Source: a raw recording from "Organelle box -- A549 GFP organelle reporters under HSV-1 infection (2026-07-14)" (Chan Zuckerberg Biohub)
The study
Live A549 human lung adenocarcinoma cells, each well carrying one GFP-tagged organelle marker, were left uninfected or infected with mCherry-tagged herpes simplex virus 1 (HSV-1) at MOI 3 and imaged on a spinning-disk confocal.

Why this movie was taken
It is one uninfected control field (well B4) of 18 for this marker, to compare with 32 infected fields; it was not chosen for what it shows. Top left: GFP-tagged MAP1LC3B, a marker for autophagosomes (maximum projection, which may not span the cells' whole depth). Top right: label-free phase, one plane. Bottom left: the virus's mCherry channel, one plane; no virus was added here. Bottom right: Hoechst (DNA), one plane. Seven frames at 0, 3, 6, 9, 12, 15 and 18 h after virus was added to the infected wells; no clock is printed. 0.351 µm per pixel. Fluorescence is reduced in size, with gamma 0.7 and fixed contrast; the brightest parts can saturate. Bleaching, drift and focus are uncorrected. Cells can move, divide or detach unseen between frames.

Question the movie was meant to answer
Without infection, how do the MAP1LC3B signal, the cells and their nuclei look over 18 h, and does anything change?

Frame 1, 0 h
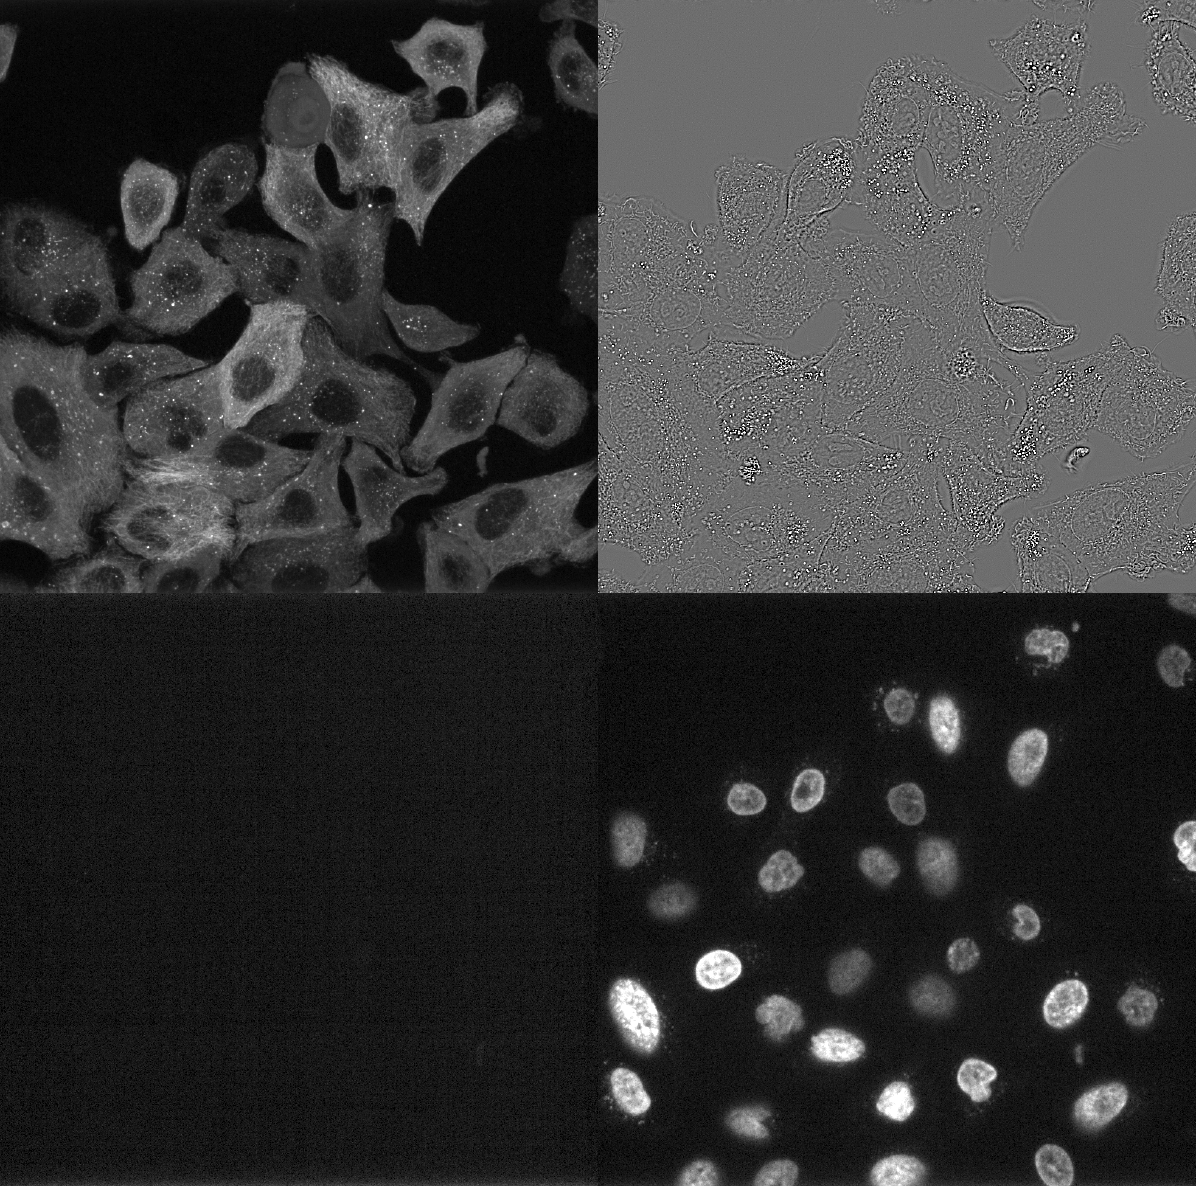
These are A549 lung epithelial cells expressing GFP-tagged MAP1LC3B. Soluble LC3B is spread through the cytoplasm; when autophagy is triggered, it is joined to phosphatidylethanolamine on growing autophagosome membranes, which then appear as puncta before they fuse with lysosomes. HSV-1 is known to interfere with autophagy, so this uninfected field shows what the reporter and the cells do without virus.

At 0 h most cells combine diffuse cytoplasmic LC3B with scattered puncta, consistent with basal autophagy, although puncta alone cannot separate rapid formation from slow clearance. Expression differs between neighbours, and the reporter is largely kept out of nuclei. Several cells, including those at the upper edge, carry LC3B along fine fibres, most strongly one low in the group. LC3 is a microtubule-binding protein (PMC2843706), so these are probably microtubules. A smooth cell at the upper edge has only a few faint puncta, no fibres and no nuclear exclusion; it may be unhealthy, but this is a guess.

The cells are spread and touching, with free space to move into. Interphase nuclei are oval or indented, some lobed, and none is clearly mitotic; blurred, dim nuclei may simply lie off the single plane. Faint Hoechst specks beside several nuclei could be mitochondrial DNA or dye in lysosomes. The mCherry channel shows no viral expression, as expected.

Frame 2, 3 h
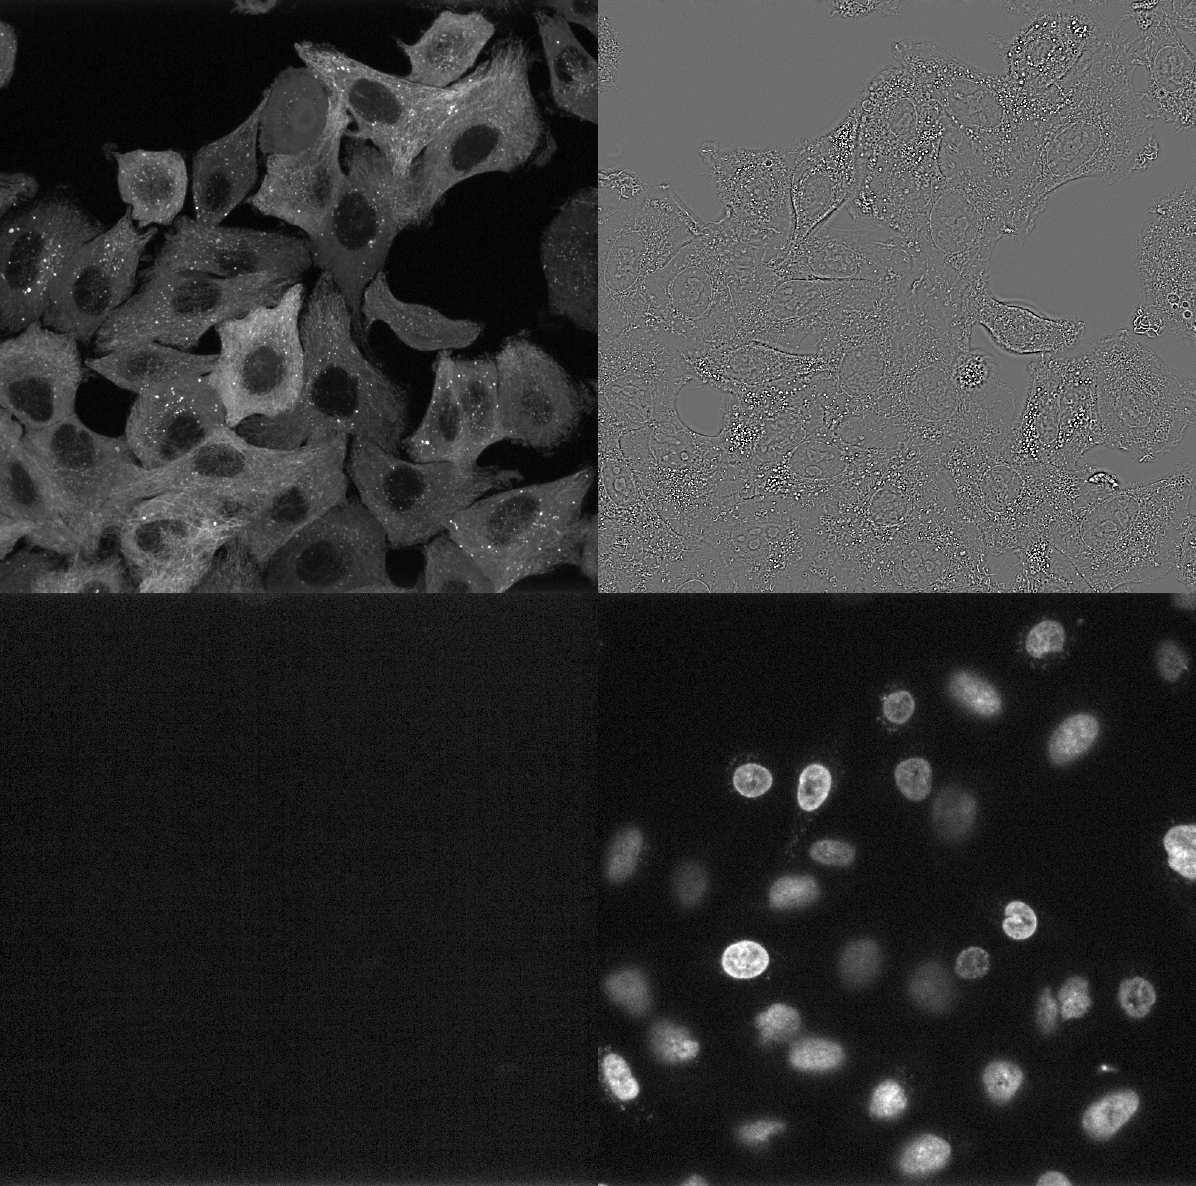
The cells keep cycling and migrating, as healthy uninfected A549 cells should. The large, bright nucleus at the left edge has been replaced by two smaller ones in adjoining cells. On the right, one oval nucleus has likewise given way to a close pair, with a boundary already visible between their two cell bodies. Both cells probably divided between frames, although mitosis itself was not caught and a neighbour moving in cannot be fully excluded. The parents' strong Hoechst signal would fit replicated DNA, but focus also affects brightness in this single plane.

The pointed cell at the upper right edge has spread a broad, fan-shaped lamella into free space, probably by actin-driven protrusion.

LC3B remains diffuse with scattered puncta, which fits continuing basal autophagy with no field-wide induction. The fine LC3B fibres persist in several spread cells and fan out through the new lamella, as expected if microtubules extend into it. The smooth cell persists, and no viral expression appears.

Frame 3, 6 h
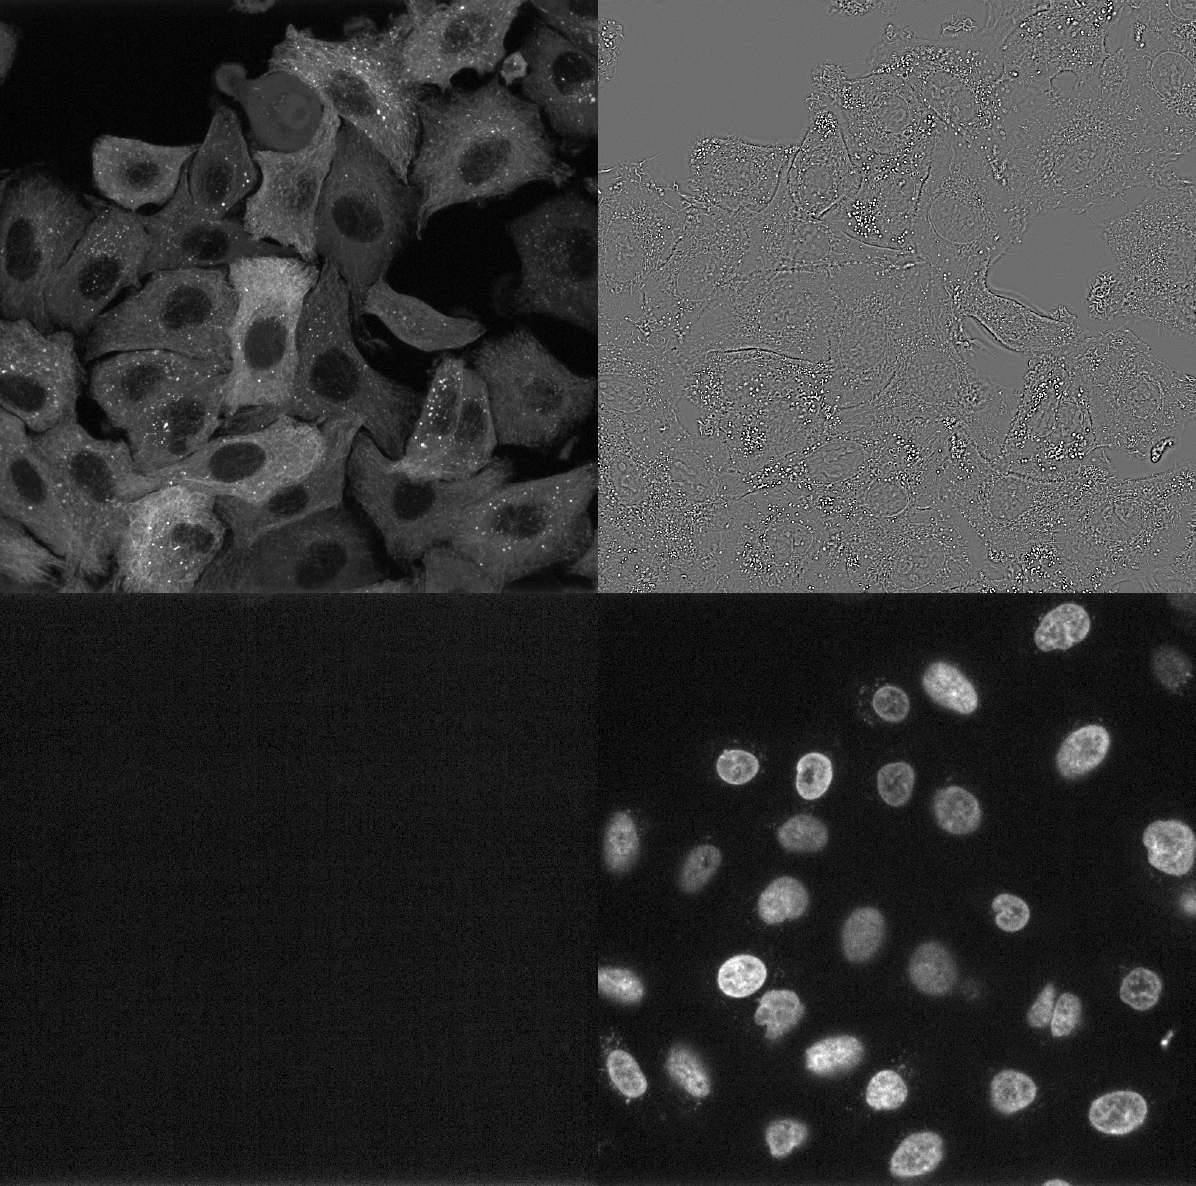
The cells keep rearranging as a loose, motile epithelium. The fan-shaped cell has pulled its lamella back into a compact polygon with fine spikes, probably retraction fibres, so that protrusion was temporary. Its small neighbour at the top has spread, and that cell's nucleus has broadened from about 250 to 325 µm², probably flattened as the cell spread. Cells around the gap on the left have narrowed it to roughly half without closing it. No new nuclear doubling is evident; the close pair on the right now lie pressed together, but a boundary still runs between their cell bodies, and the larger puncta are concentrated in one of the two, so the probable sisters already differ in autophagosome load. Several blurred nuclei have sharpened, which fits a focus change rather than altered chromatin. One small nucleus right of centre has faded instead, perhaps as its cell moved out of the plane.

LC3B puncta still vary between cells without a shared rise, consistent with basal autophagy. Fibres are less obvious in some cells, perhaps because shape or focus changed.

The smooth cell has pushed out a rounded, bleb-like lobe, strengthening the guess that it is unhealthy, though death is not shown. With no viral mCherry signal, HSV-1 is an unlikely cause.

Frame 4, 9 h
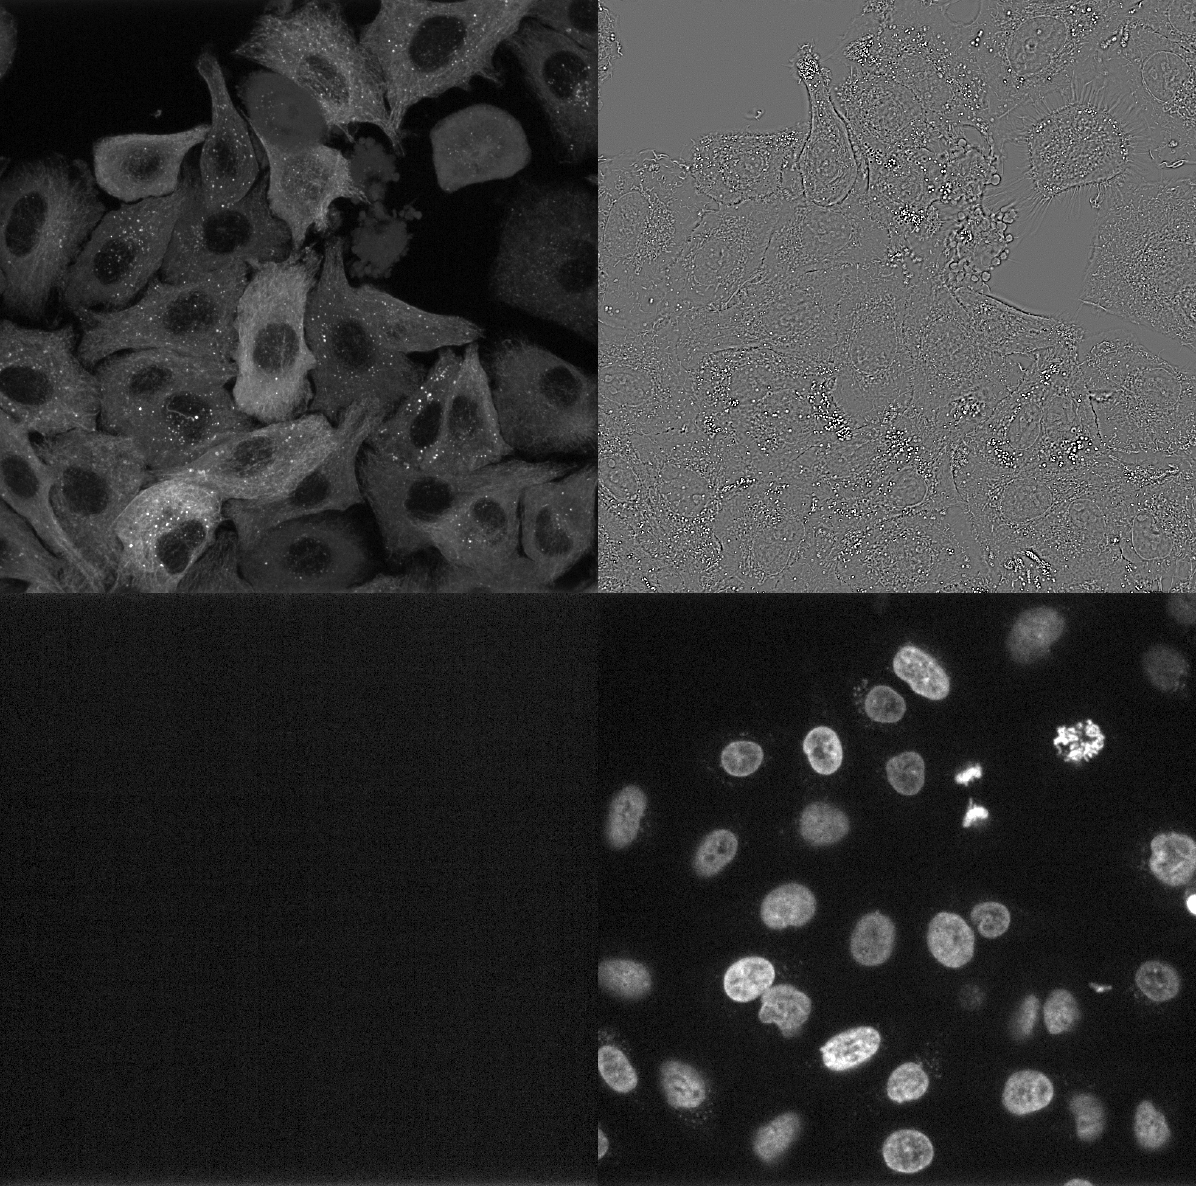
Mitosis is now caught directly in this control field. The formerly fan-shaped cell has condensed its chromatin into separate chromosomes arranged in a ring, which fits prometaphase. It has contracted, leaving radiating retraction fibres, and its LC3B fills the cell with no dark nucleus, as expected once the envelope breaks down. LC3B is about a third brighter in the ring's centre, probably because it binds spindle microtubules. Its puncta are small and hard to see. Autophagosome formation is repressed in mitosis, but LC3 puncta are a poor readout of this because they can persist for about 30 min (PMC7138195), and the thicker cell may also hide them.

Beside it, one oval nucleus has become two compact chromatin masses in two strongly blebbing, dim LC3B lobes. This is probably late anaphase or telophase, when polar blebbing is common, but apoptotic fragmentation is not excluded. Another very bright, compact chromatin mass is cut off by the right edge and cannot be staged.

At the lower right, two adjoining cells with smaller nuclei replace one, so another division is likely. The close pair has moved apart, favouring separate daughters.

The smooth cell's lobe is gone and its nucleus is intact, weakening the case that it is dying. Elsewhere LC3B shows no shared change, and no viral signal appears.

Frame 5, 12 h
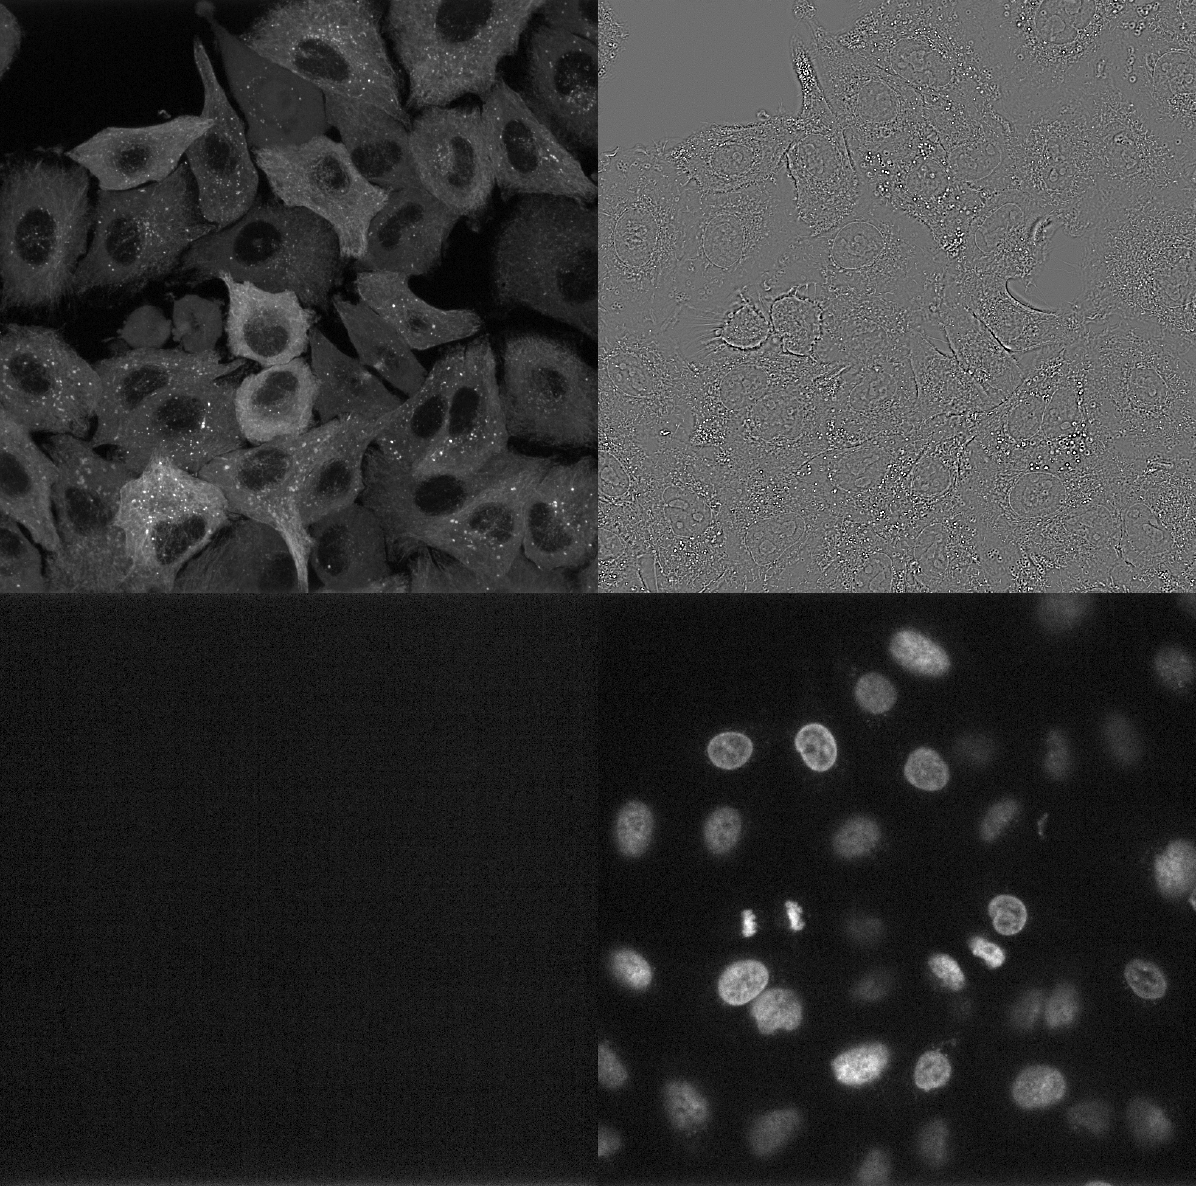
The cells are proliferating briskly. Where the prometaphase cell stood, two spread cells now lie with interphase nuclei, so it very probably completed mitosis. LC3B is again excluded from their nuclei and puncta are visible, as expected once the envelope re-forms, although flattening could also reveal puncta hidden by rounding. The blebbing pair has likewise become two spread, intact cells, which favours telophase and argues against the apoptosis left open at 9 h.

Left of centre, another cell has replaced its oval nucleus with two parallel, condensed chromatin plates in two rounded, dim LC3B lobes: late anaphase or telophase. The bright central cell has become two similarly bright cells, and its right-hand neighbour's nucleus has given way to two small, compact ones, probably recent daughters in early G1. Those daughters carry bright LC3B foci facing each other across their shared border, probably microtubules flanking the midbody or gathered at centrosomes. At the lower edge, a fifth cell's nucleus of about 310 µm² has become two smaller ones in adjoining cells, so it too probably divided.

The smooth cell has spread into a polygon with an intact nucleus, so my earlier suspicion that it was unhealthy now looks wrong. Many nuclei blur from focus. LC3B puncta show no field-wide rise, and no viral signal appears.

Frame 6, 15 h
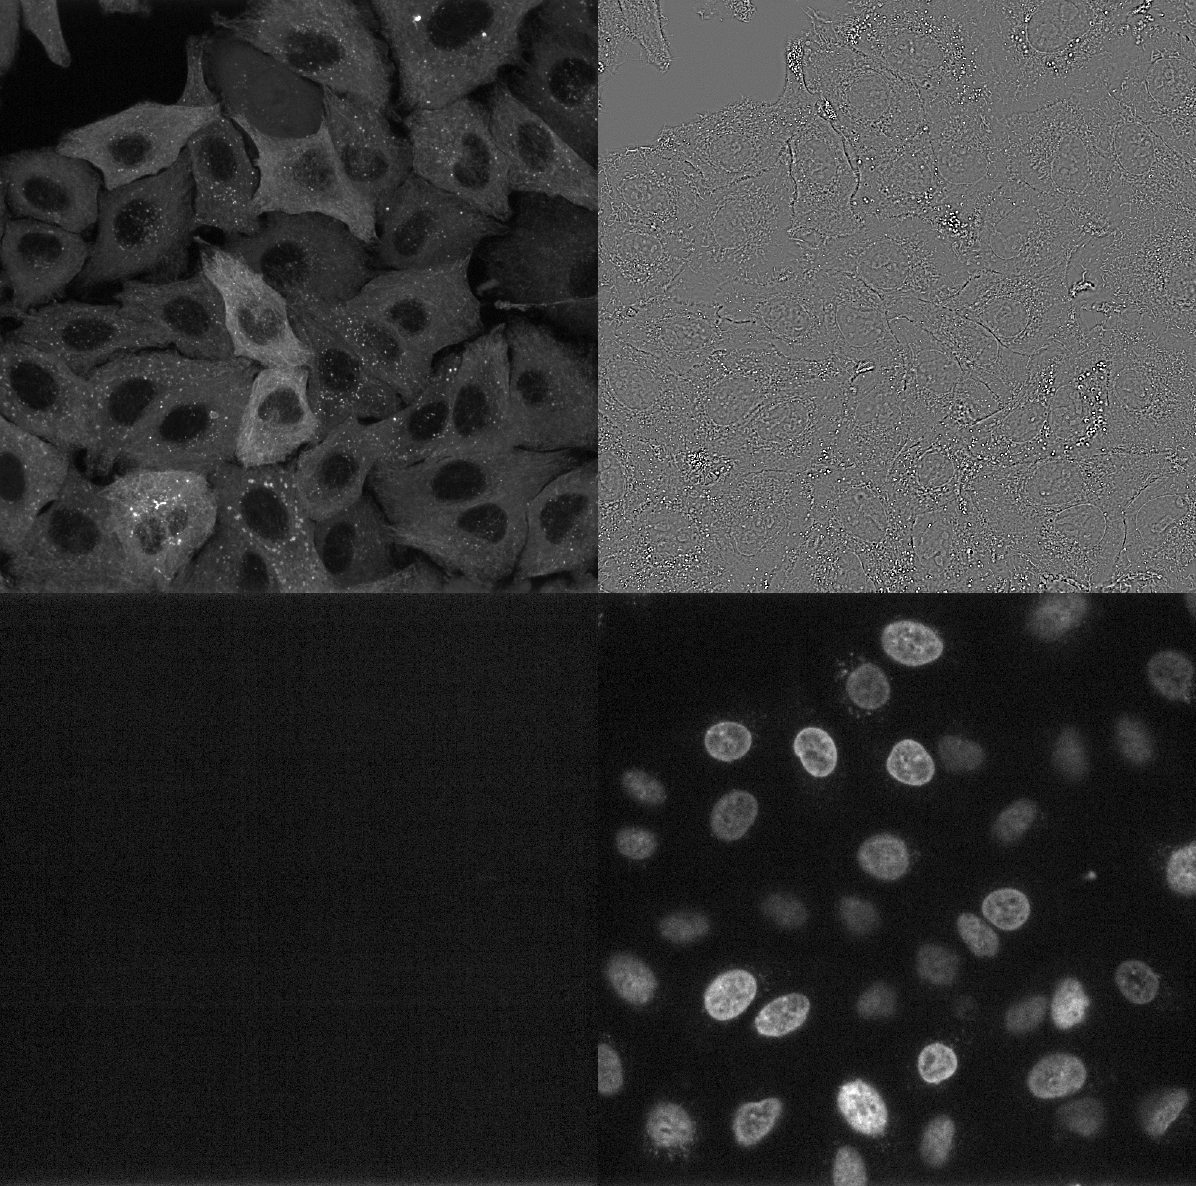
The recent mitoses have resolved into spread daughters and the cells are filling the group's internal gaps, while no mitotic figure is visible now. The two anaphase/telophase lobes left of centre have become separate, flattened cells with oval nuclei. LC3B is again excluded from those nuclei and puncta are visible, repeating the recovery seen in the earlier pair. The two small, compact nuclei to the right have relaxed into smoother ovals, consistent with early G1 decondensation. At the left edge, two small cells replace one larger cell, probably after another unseen division.

LC3B puncta still vary without a field-wide rise. The brightest cell at the lower edge now gathers larger puncta near its nucleus, as does its neighbour, perhaps because autophagosomes move toward perinuclear lysosomes or are cleared slowly; flux was not measured.

The smooth cell has returned from a polygon to an oval but keeps an intact nucleus, so its shape change looks reversible. More Hoechst specks surround that nucleus, though focus may contribute. No viral signal appears.

